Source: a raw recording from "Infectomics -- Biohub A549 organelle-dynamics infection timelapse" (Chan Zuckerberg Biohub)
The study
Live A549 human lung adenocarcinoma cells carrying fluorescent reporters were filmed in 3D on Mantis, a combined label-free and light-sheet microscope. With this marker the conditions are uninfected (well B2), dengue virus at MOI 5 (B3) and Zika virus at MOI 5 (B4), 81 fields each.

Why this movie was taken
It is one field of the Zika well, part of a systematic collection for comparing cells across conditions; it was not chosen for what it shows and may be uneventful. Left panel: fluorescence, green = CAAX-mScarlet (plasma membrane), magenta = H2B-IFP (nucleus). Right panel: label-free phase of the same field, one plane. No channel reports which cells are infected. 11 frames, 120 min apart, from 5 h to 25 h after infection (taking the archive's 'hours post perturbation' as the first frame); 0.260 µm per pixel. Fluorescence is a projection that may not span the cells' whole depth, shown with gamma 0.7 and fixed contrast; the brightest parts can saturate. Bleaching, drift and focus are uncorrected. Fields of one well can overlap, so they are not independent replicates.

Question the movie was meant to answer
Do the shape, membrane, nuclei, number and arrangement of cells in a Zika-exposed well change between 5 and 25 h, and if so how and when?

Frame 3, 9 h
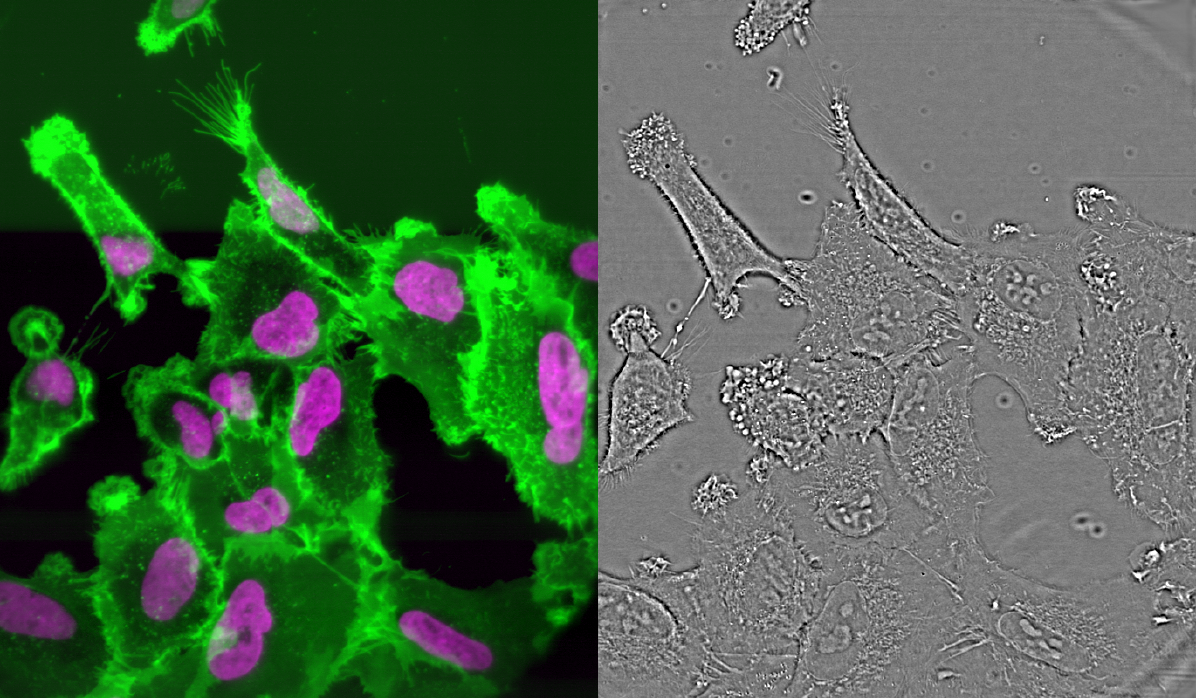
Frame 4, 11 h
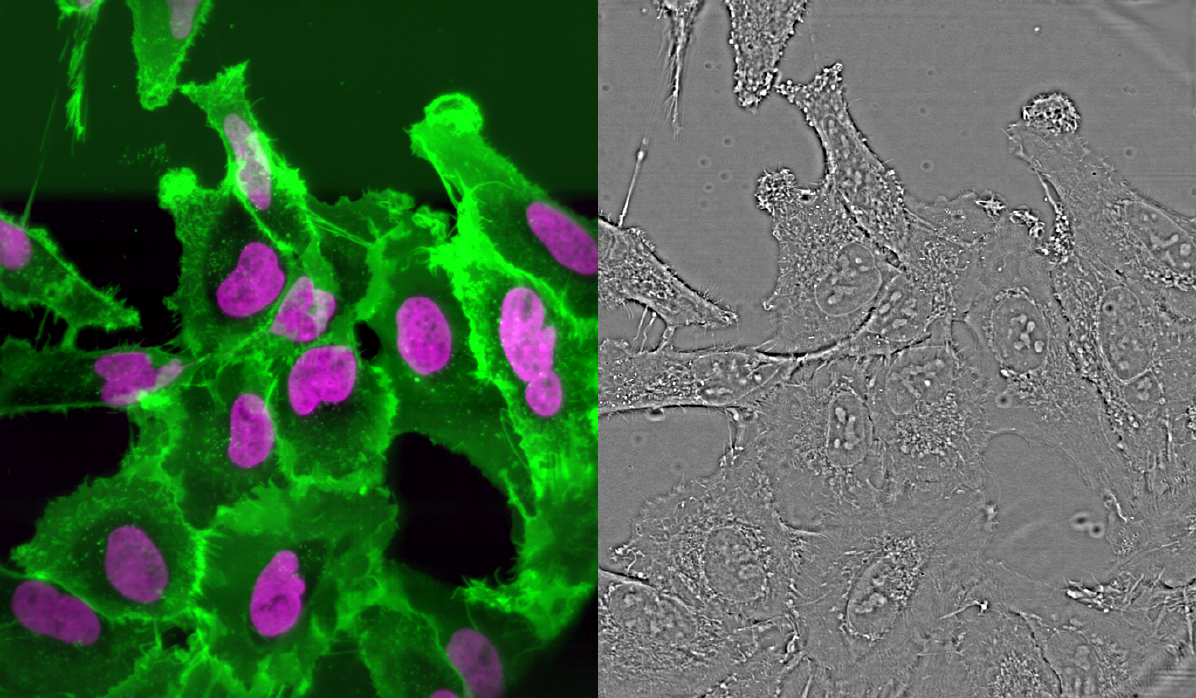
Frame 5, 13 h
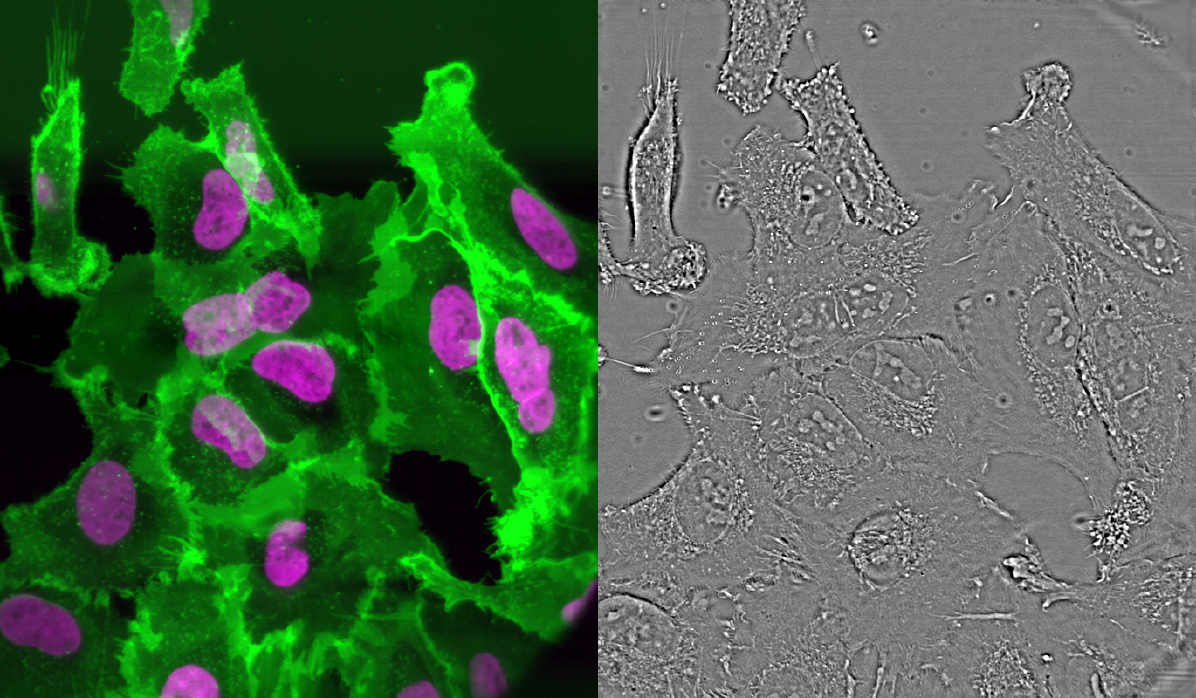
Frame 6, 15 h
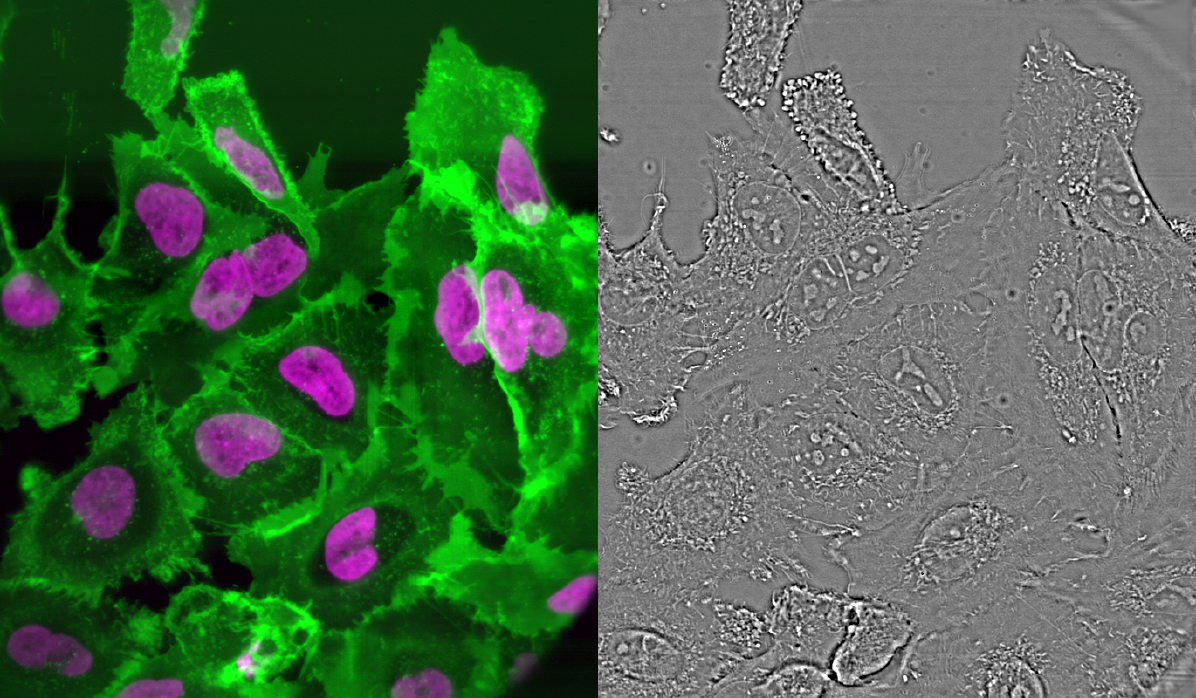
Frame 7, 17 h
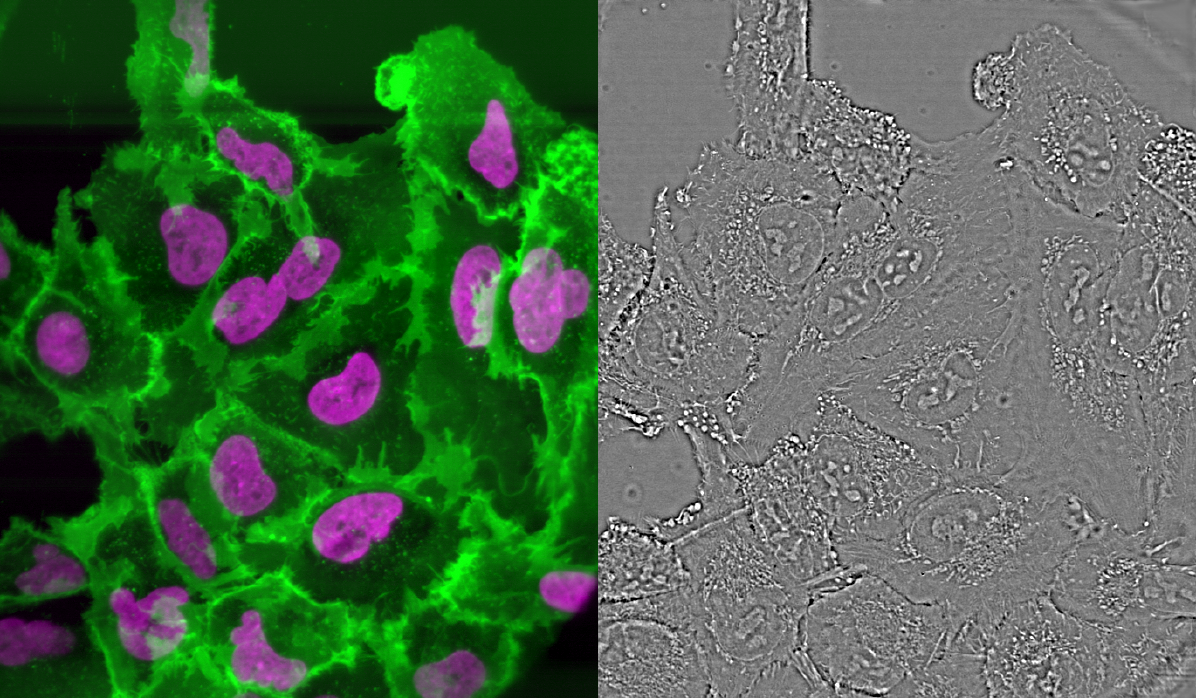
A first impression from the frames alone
Bridge-linked sisters rejoin and become one likely binucleate cell. Frames: two nuclei joined by an H2B-IFP thread at 11 h lie together from 13 h, stay paired for about 12 h, and share one continuous CAAX outline by 23-25 h. Knowledge: unresolved chromatin bridges can cause late furrow regression. Inference: this is a possible record of the whole route, from bridge through re-approach to binucleation, in an interphase-like cell that had already elongated away. Fusion, or two overlapping cells, is not excluded.

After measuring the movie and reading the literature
Bridged sister cells come back together as one
In one example, two lung cancer cells joined by a thin DNA-containing thread came back together within two hours and probably ended as one cell with two nuclei, a known way for cell division to fail that cannot be linked here to Zika virus.

The deciding tests, a z-stack and 5-10 min imaging, cannot be run here, so what follows is one event read from a 2 h projection series.

When chromosomes fail to separate cleanly, sister nuclei stay tied by chromatin through the canal joining the daughters. The canal may be cut, persist, or reopen into one cell with two nuclei. This movie probably records the last outcome once.

Seen. At 11 h a thin H2B thread joins two nuclei 47 µm apart, clear in six of seven cross-sections and following a membrane strand also visible in phase. At 13 h two nuclei lie 16 µm apart and stay 15-21 µm apart to 25 h; contact or overlap fades at 23 h and a gap appears at 25 h. At 23-25 h one outline encloses both, and phase shows a common organelle zone. Among 167 separated neighbour pairs in six movies, the two lowest membrane peaks between nuclei are this pair at 23 and 25 h.

Against. The thread's weakest point is near background, and an automatic ridge score places it only at the 99th percentile of 691 corridors. The membrane ratio, unlike the absolute peak, overlaps 10 of 165 controls; thresholds were chosen after seeing the pair, and the control does not cover touching nuclei at 15-21 h. At 13 h a membrane sheet covers one nucleus. The 11 to 13 h link is the best assignment by a modest margin; the 9 to 11 h link is ambiguous, so the birth of the pair, and strictly their sisterhood, is inferred.

Could the projection cause it? It could hide a thin border or make separate nuclei seem to touch. It would less easily produce the shared outline, shared organelles and a 31 µm approach together. Two-hour sampling hides whether the canal reopened or cut cells fused.

Infection. Nothing links this to Zika. Threads occur in three of three uninfected movies opened, and in one a bridged pair separated instead, thread visible to 25 h. The full sequence occurred in none of five other movies.

Literature. The record has no paper. In the nearest paper opened, PMC3343085, 3 of 14 bridged mammary cells became binucleate 4.6-12 h after anaphase. PMC4891019 describes late regression and re-approach followed by fusion in asbestos-treated cells. What is left is one A549 example with a membrane label and a large separation before return: a new case of a known kind.

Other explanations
(1) Completed division, then sister-cell fusion or re-joining: same end state, not separable at 2 h intervals; a thread still present at 11 h argues against it. About 10%.
(2) Two flattened cells with no visible border: the projection could hide a thin boundary, and the CAAX ratio alone overlaps 10 of 165 controls; against it, absolute peak lower than all 165 controls, dark nuclear gap at 25 h, shared organelle zone. About 12%.
(3) Mis-tracking, so the 13 h pair is not the 11 h bridged pair: needs a 49 µm jump and the cost margin is modest, 571 vs 507 px. About 10-15%, overlapping the other rivals.
(4) Thread is bleed-through or an out-of-focus edge: bleed at most about 6 grey levels, thread up to 49, but the ridge score is only at the 99th percentile. About 5%.
(5) Zika-induced failure or virus-driven fusion: no infection marker, n = 1, threads in uninfected cells. Under 5%.

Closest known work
Nearest: PMC3343085 (opened). H2B-GFP imaging of human mammary cells; of 14 bleomycin-treated cells followed 22 h, bridges broke in 5, 3 became binucleate 4.6-12 h after anaphase by furrow regression, 4 stayed joined by a nuclear string; strings still seen at 21.3 h. Same: persistent bridge, late binucleation, alternative persistent string. Differs: cell type, induced bridges; passages read do not describe nuclei 47 µm apart returning or a live membrane marker.
PMC4891019 (opened): RPE-1 and lung-cancer LC-HK2 cells regress 4-16 h into cytokinesis; in some, the bridge seemed resolved, then daughters approached and fused. Same: late re-approach and binucleation. Differs: asbestos treatment.
PMC8699595 (opened): review; furrow regression is a standard outcome of chromatin bridges.
PMC2851613 (opened): HeLa H2B-GFP time-lapse of bridges and micronuclei; less close.
PMC12577367, PMC12217976 (abstracts only): abscission checkpoint with bridges; the latter reports abandoned cytokinesis without BLM.
Left as new: one example in A549 with a membrane label and a large separation before return.

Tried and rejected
Bleed-through as the source of the thread: rejected. Automatic ridge score: not decisive, 14.87 vs 99th percentile 14.77, and the comparison set itself contains threads. Membrane test against 167 neighbour pairs: absolute peak favours one cell at 23-25 h, ratio alone does not separate cleanly, thresholds post hoc. Tracking from 9 h: ambiguous, so the parent division is not claimed. H2B sum as lineage proof: not used, since signal changes with compaction and projection (9 h pair 713+696, 11 h pair 1377+1122). Zika specificity: unsupported. Two searches found no Zika-specific bridge-binucleation report. Not possible here: z-stack, 5-10 min imaging, midbody or envelope marker, blinded scoring of all fields.

